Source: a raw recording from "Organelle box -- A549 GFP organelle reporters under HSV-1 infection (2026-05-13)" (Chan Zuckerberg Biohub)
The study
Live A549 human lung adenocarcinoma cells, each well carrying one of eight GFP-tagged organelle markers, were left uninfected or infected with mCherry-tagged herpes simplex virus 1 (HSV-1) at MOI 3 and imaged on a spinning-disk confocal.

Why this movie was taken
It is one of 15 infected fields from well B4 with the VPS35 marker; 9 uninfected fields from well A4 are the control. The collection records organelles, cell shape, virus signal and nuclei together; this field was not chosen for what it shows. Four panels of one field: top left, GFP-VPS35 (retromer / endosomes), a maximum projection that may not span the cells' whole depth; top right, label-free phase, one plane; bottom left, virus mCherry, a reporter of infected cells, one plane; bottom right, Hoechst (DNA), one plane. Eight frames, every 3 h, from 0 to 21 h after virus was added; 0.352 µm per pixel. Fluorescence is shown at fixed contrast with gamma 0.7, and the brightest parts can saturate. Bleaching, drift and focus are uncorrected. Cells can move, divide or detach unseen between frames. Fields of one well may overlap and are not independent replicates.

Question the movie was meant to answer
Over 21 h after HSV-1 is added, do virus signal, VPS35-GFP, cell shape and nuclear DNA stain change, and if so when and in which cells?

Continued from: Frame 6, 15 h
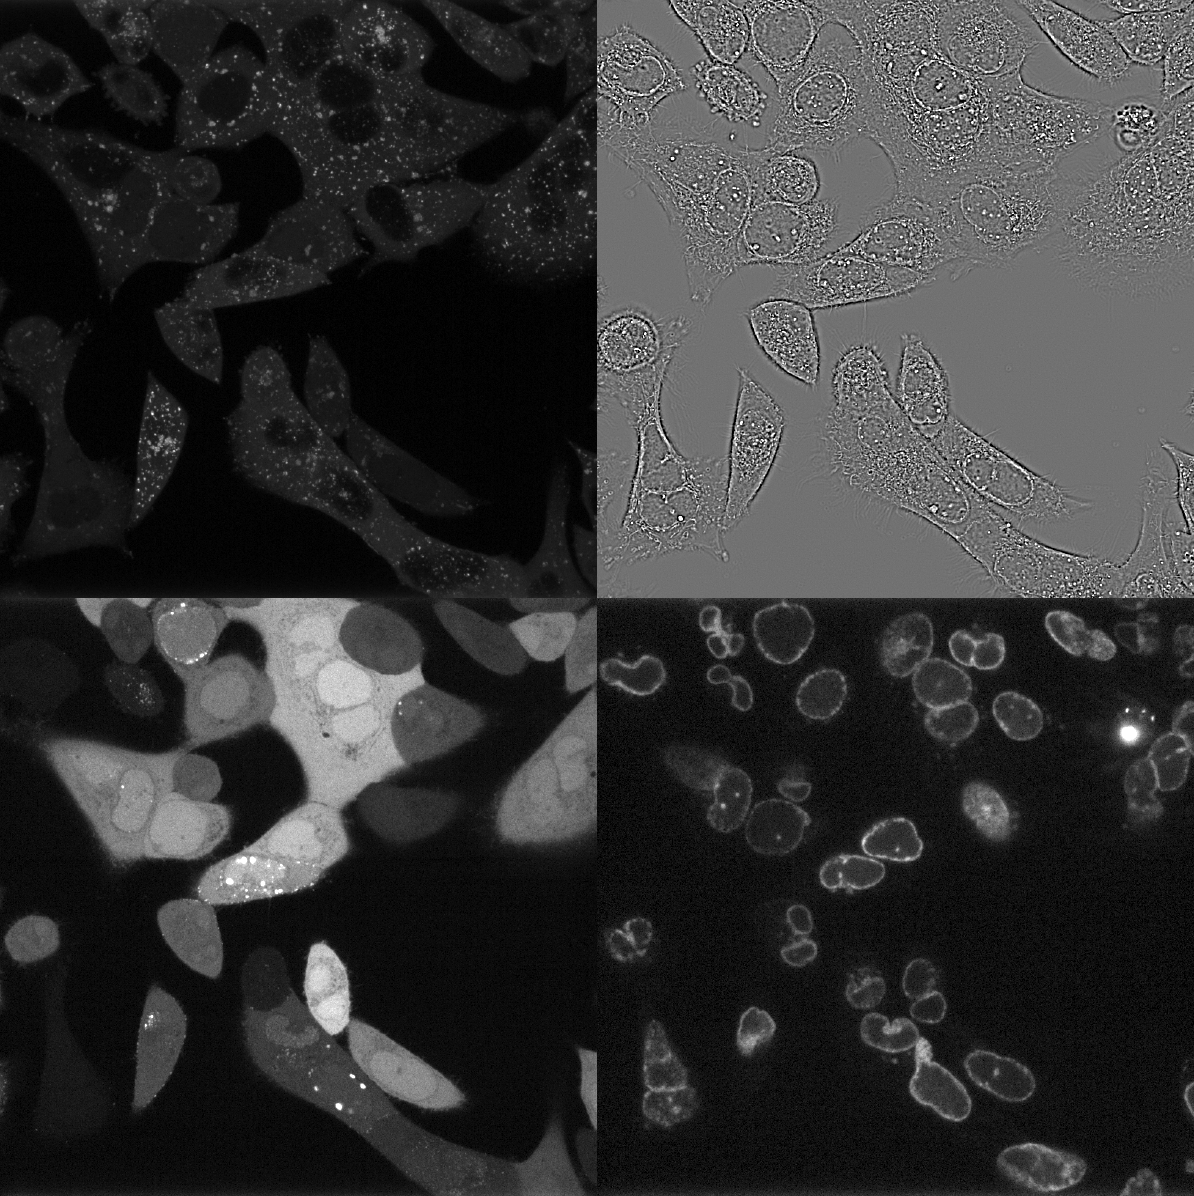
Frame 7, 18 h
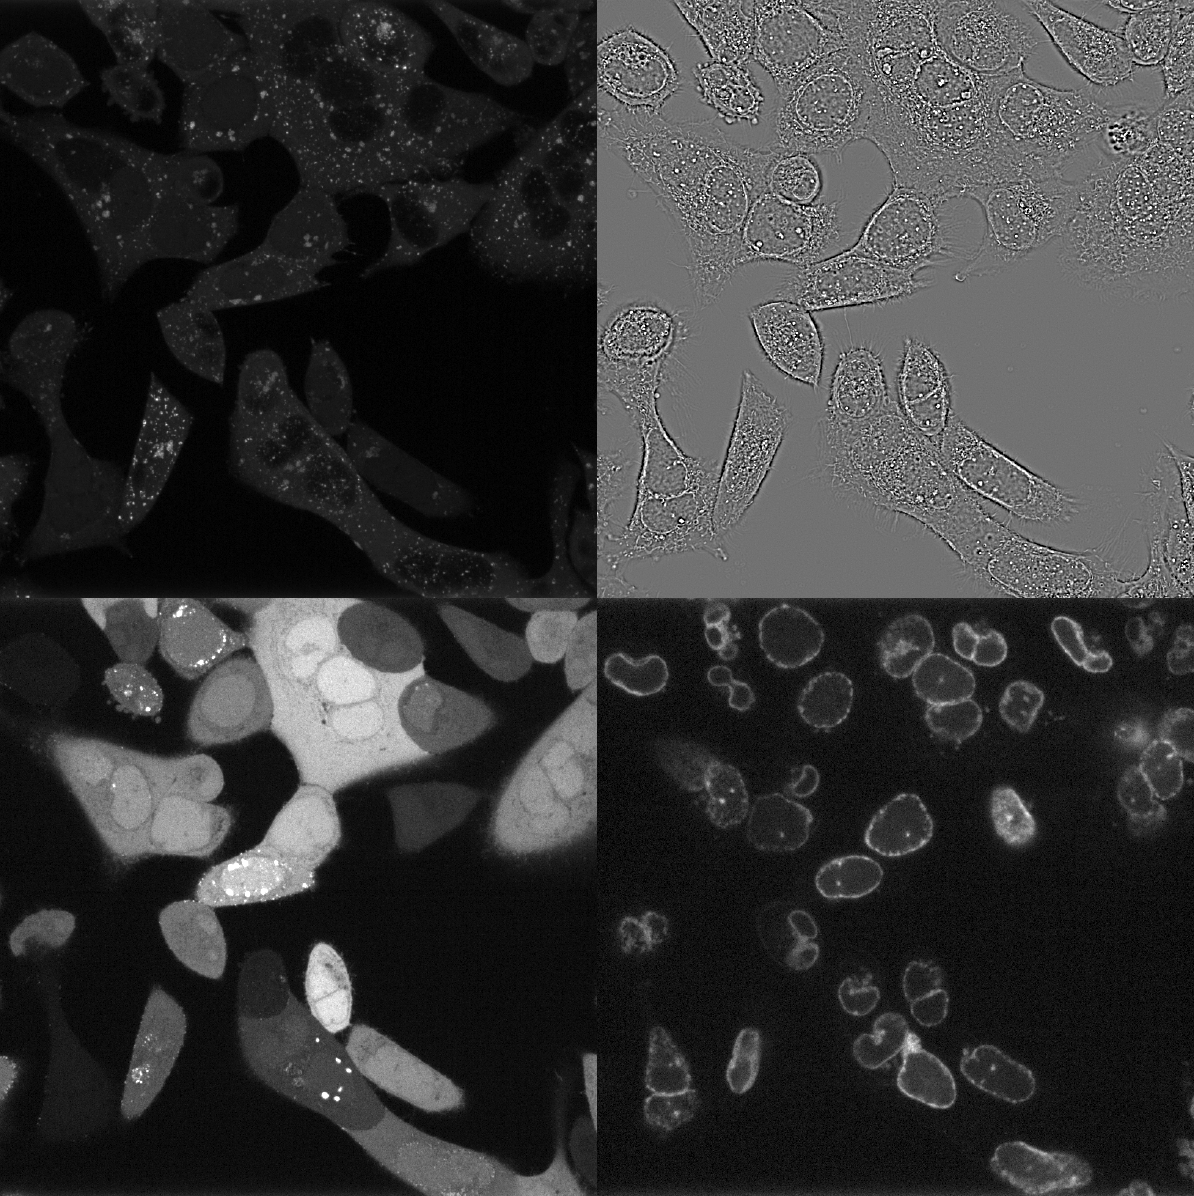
Infected cells are still enlarging their chromatin-poor nuclei and redistributing viral products. The bright central cell's nucleus has swollen and rounded, and the bright spindle cell's two nuclei stay pressed together across a thin septum, consistent with growing replication compartments. The upper-right cell now concentrates reporter in an irregular nucleus.

The cell with a beaded nuclear rim has spread. Its foci have merged into larger clusters mostly just inside that rim, with small specks now in the cytoplasm beyond it, as assembly and egress could produce. The small contracted cell brightens, its specks coarsening as it blebs. The dimmer spindle cell's specks form a cluster within its elongated nucleus.

The small round cell beside the triangular one now matches its neighbour's mCherry, so their boundary is lost in that channel. Phase still outlines it, so overlap with independent expression fits better than fusion.

The lower-edge cell brightens. Some hollow-nucleus cells on the left hold only faint mCherry, about 2–3% of the brightest cell's. The cell with the grainy, once-lobed nucleus retracts.

Those faint cells have nearly lost their VPS35 puncta, so retromer change does not depend on strong reporter. Elsewhere puncta gather into few juxtanuclear clumps, and VPS35 haze now fills several strongly positive nuclei that once excluded it, though not the brightest cell's. Altered nuclear exclusion could explain this, as could GFP fragments or overlying cytoplasm.

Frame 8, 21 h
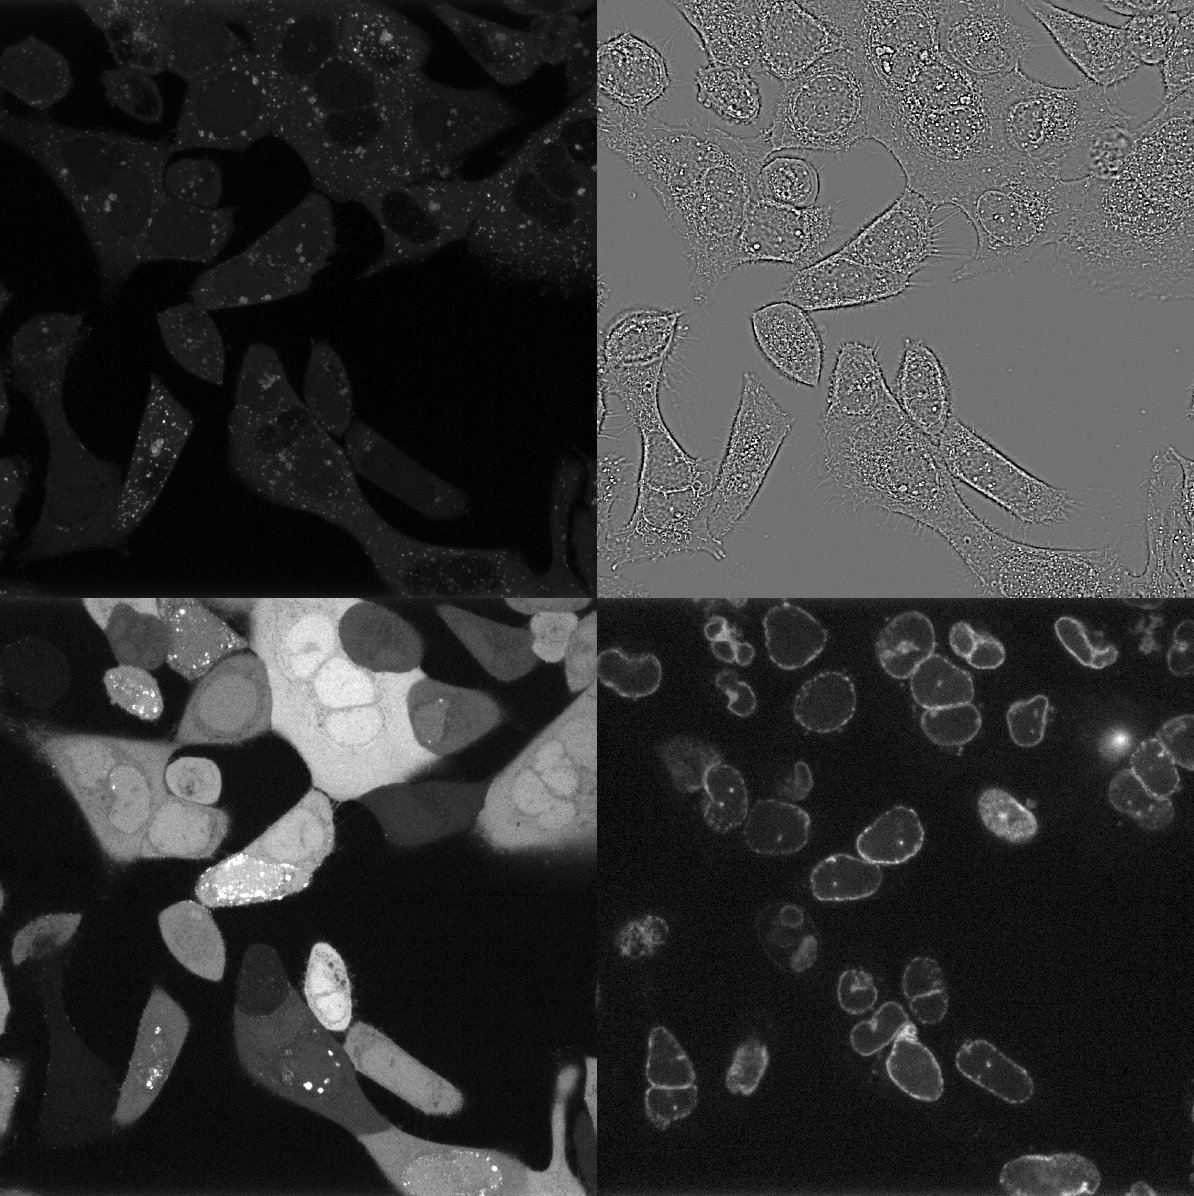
Infection has largely plateaued in the brightest cells, and redistribution of viral products now dominates. The cell below the bright central one is packed with foci over and around its nucleus, while the upper cell's large clusters have broken into scattered smaller specks on both sides of its chromatin rim. The bottom cell, mostly diffuse at 18 h, now has a granular nucleus with foci along its rim. That repeats the upper cell's 15 h pattern, so cells probably pass through assembly and redistribution asynchronously. The small contracted cell keeps brightening and its blebs have subsided.

The small round cell is again sharply bounded, as expected if it only overlaps its triangular neighbour.

The weakly positive cell that retracted at 18 h has re-spread, and its still-grainy nucleus has widened. The faint hollow-nucleus cells on the left have stopped brightening, at about 2–3% of the brightest cell's mCherry.

VPS35 puncta have thinned to about 42 per 1,000 µm² of cell, from 65 at 0 h, and hold about 14% of the GFP instead of 20%. Uninfected fields keep 63–67 and 21–22% while dimming less, so neither bleaching nor flattening explains the loss well. Many cells now hold a few coarse clumps in haze, including cells with little reporter, while the dimmer spindle and multinucleate cells keep many puncta. Retromer endosomes therefore remodel across the infected population, but not in step with mCherry.

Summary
Infected A549 cells express viral genes, remodel their nuclei and endosomes, and redistribute viral products, each on its own schedule. At 0 h they formed a patchy sheet with textured chromatin, VPS35 puncta and no reporter. By 3 h, many cells were contracting and separating, some with rim-biased chromatin. Weak mCherry appeared at 6 h, when one spread positive cell already had a nucleus with two chromatin-poor compartments. Expression rose sharply by 9 h, and by 12 h many strongly positive cells had more reporter in the nucleus than in the cytoplasm. Chromatin at the rim and swelling nuclei fit the replication compartments known from HSV-1, although viral DNA was not imaged. Reporter foci, clear from 9 h, began mostly inside nuclei; by 21 h some cells also had them in the cytoplasm, as assembly and egress might produce. Many contracted cells re-spread, and most stayed attached. Meanwhile VPS35 puncta thinned steadily and coarsened into fewer, often juxtanuclear clumps, so retromer endosomes were remodelled rather than abolished.

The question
All four readouts change. Virus signal is absent at 0 and 3 h, weak in several cells at 6 h, strong by 9–12 h, and still reaching late cells at 15–21 h. Hoechst starts to change from about 3 h; by 9–12 h roughly a third of nuclei are clearly brighter at the rim than inside, including some in cells with little reporter, against at most 5% in three uninfected fields. Cells contract mostly at 3–9 h, before or around reporter onset: coverage falls from 75% to 55% of the field and then barely recovers, while uninfected sheets spread to 88–99%. VPS35 puncta fall from about 65 to 42 per 1,000 µm² of cell, starting by 3 h, and their share of the GFP falls from 20% to 14%; uninfected fields stay at 61–68 and 21–22%. Two other infected fields agree. In the same fields, VPS35 haze becomes less excluded from nuclei, which projection could partly explain. Individual VPS35 change does not track mCherry. All infected fields share one well, as do the controls, so well-to-well effects remain possible, and part of the GFP dimming occurs without virus.

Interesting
1. Some left-hand cells have hollow nuclei and few VPS35 puncta, yet hold only about 2–3% of the brightest cell's mCherry at 21 h. They have been faintly positive since 9 h, so they are probably infected but express little reporter. Replication with weak or lost reporter could explain this; focal plane could add to it. Uninfected nuclei do not hollow like this. Staining ICP4 and ICP8 and labelling viral DNA would test it.

2. Contraction is absent from the uninfected fields, so virus or its inoculum probably causes it, and it begins before detectable reporter. It could be an entry-triggered actomyosin response or an effect of early viral proteins. UV-inactivated virus and mock inoculum, with and without ROCK inhibition, would separate these.

3. Retromer endosomes thin and clump. Elsewhere, early endosomes gather beside the nucleus as HSV-1 late expression begins (PMC7948757), so VPS35 may be following membranes drawn to virus assembly sites. Loss of VPS35 from membranes is another possibility. The change is well supported, its cause is not. Staining EEA1, a TGN marker and glycoprotein C in the same cells would test it.

4. Some cells build nuclear foci and later show cytoplasmic specks, while the brightest multinucleate cell stays mostly diffuse. This could reflect infection stage, or unassembled protein: some tagged capsid proteins aggregate in nuclei without capsids (PMC3432071), though the tag here is unknown. Imaging every few minutes in three dimensions, with capsid staining, would test it.

